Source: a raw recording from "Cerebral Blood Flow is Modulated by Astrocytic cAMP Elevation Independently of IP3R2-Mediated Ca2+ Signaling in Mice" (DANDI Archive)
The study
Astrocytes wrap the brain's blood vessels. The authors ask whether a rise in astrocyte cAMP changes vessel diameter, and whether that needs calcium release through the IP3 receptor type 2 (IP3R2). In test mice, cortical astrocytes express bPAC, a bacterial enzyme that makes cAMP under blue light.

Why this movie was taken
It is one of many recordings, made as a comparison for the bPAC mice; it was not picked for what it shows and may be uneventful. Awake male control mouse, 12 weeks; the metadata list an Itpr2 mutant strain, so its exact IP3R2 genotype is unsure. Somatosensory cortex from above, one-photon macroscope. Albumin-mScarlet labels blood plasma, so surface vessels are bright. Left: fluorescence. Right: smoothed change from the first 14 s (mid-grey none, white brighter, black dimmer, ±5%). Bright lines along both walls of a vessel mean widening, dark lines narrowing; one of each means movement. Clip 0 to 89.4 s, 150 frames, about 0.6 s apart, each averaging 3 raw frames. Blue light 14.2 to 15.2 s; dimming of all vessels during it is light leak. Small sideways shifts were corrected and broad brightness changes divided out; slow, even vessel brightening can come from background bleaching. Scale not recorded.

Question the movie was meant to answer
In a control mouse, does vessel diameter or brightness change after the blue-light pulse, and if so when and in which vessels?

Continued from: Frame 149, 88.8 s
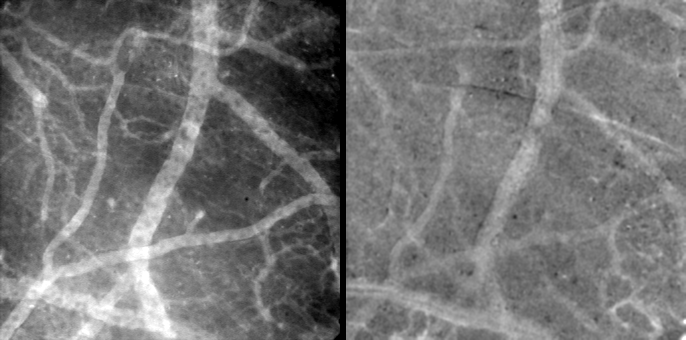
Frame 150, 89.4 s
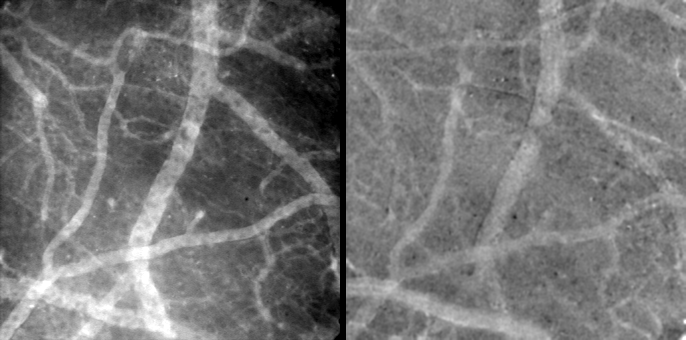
The probable arteries end the clip at about their resting calibre. The crossing branch brightens across its width with a faint lower edge and the left branch brightens a little, but neither is more than about 2% wider than baseline, within their resting scatter, so plasma content, bleaching or slight movement explains this better than a new dilation. The central vein has a thin dark edge on one side only, which fits movement rather than a calibre change.

Small vessels exchange contents faster. The thin vessel's dark stretch between the left artery and the vein weakens, while its part beyond the artery brightens, probably as plasma-rich blood replaces red-cell-rich blood. In the lower-right network, the bright lower branches fade while the limb stays moderately bright, as plasma-rich blood probably leaves the branches.

Overall, the arteries widened briefly at the pulse, but similar swings came before and long after it. This single recording therefore shows no light response that can be told from spontaneous swings, though it cannot exclude one, and no venous widening.

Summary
Pial arteries set cortical blood supply through smooth-muscle tone, while veins drain it largely passively. Here the probable arteries, one connected tree, repeatedly changed calibre together. They narrowed by 1–2% at 1.8–4.2 s, widened at 7.2–9.0 s (about 10% in the left branch, 6% in the crossing branch), and narrowed by 2–3% just before the light, at 13.2–13.8 s. They widened again at 15.0–15.6 s, around the blue pulse (12% and 14%), lost about half or more of this by 16.2 s and nearly all by 17.4 s. Similar widenings came near 27.0–28.8 (16% and 9%), 43.8–47 (18% and 13%, then a dip below rest) and 64.2–66.6 s (16% and 12%), each about 2–3 s long at half height. Smaller shared widenings of about 4–6% came near 39, 72 and 83 s. Smooth muscle probably relaxed and regained tone with arousal, movement or vasomotion. In awake mice such movement-driven dilations follow neural activity rather than heart rate or other peripheral factors [PMC8802326], but no behaviour or pressure was recorded here.

The central vein never widened; its measured width drifted down by about 2% while it brightened slowly and evenly, with occasional one-sided edges. Small vessels changed within about a second, often reversing, so plasma-rich and red-cell-rich blood was probably passing through them. The lower-right network repeatedly switched bright and dark paths, including while arterial calibre was steady.

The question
This movie answers it partly. The probable arteries, slightly narrowed at 13.8 s and near baseline at 14.4 s, were 5–10% wider by 15.0 s, less than a second after the light came on, and peaked at 15.6 s in both branches and the stem below the fork. That timing is compatible with a startle, since awake pial arterioles begin to dilate about 0.6 s after running starts [PMC7556878], or with direct relaxation of smooth muscle by blue light [PMC5290324]. However, similar swings began without light at about 7, 27, 43 and 64 s. At that rate, an onset in any given second has roughly a 5% chance, so coincidence is unlikely but possible. The swing at the pulse was the briefest (about 1.4 s at half height) and the only one strongest in the crossing branch. In three other control recordings, one from the same mouse showed no widening at its pulse, one widened from about 15 s to a peak near 18 s, and one was already dilating before the light. A reliable light effect is therefore not shown, and not excluded. No sustained diameter change followed, and the vein did not widen. All vessels dimmed during the pulse through light leak. Slow, even brightening of arteries and vein could be bleaching, and small-vessel brightness fluctuated throughout.

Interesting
1. The arterial tree widened as a unit at uneven intervals of about 8–21 s. Onsets were usually together within a frame, but near 44 s the left branch led the others by about 0.5 s. This could reflect arousal or movement bouts. The shared widening is certain, the cause is not. Recording pupil, whisking, locomotion and blood pressure, with many sham and randomly timed pulses, would test it and show whether the widening at the pulse exceeds chance.

2. The lower-right network alternated between bright and dark paths (for example 47–49 s and 67–79 s); its ring and the limb toward the crossing artery changed in clear opposition. Red cells may divide unevenly at branch points, with the favoured path switching. The reversals are clear; I am moderately confident of the mechanism. Faster imaging with labelled red cells and plasma would test it.

3. The thin vessel seems to be fed from both ends. Its dark stretch was pushed toward the left artery at 8–10 s and probably again near 82–83 s, whereas at 33–34 s a dark remnant slid toward the vein, and near 50 s it brightened from both ends. Confidence is low to moderate at 0.6 s sampling. Its darkening also preceded some arterial widenings but not all. Two-photon line scans along it, with simultaneous arterial diameter, would measure flow direction and any coupling.

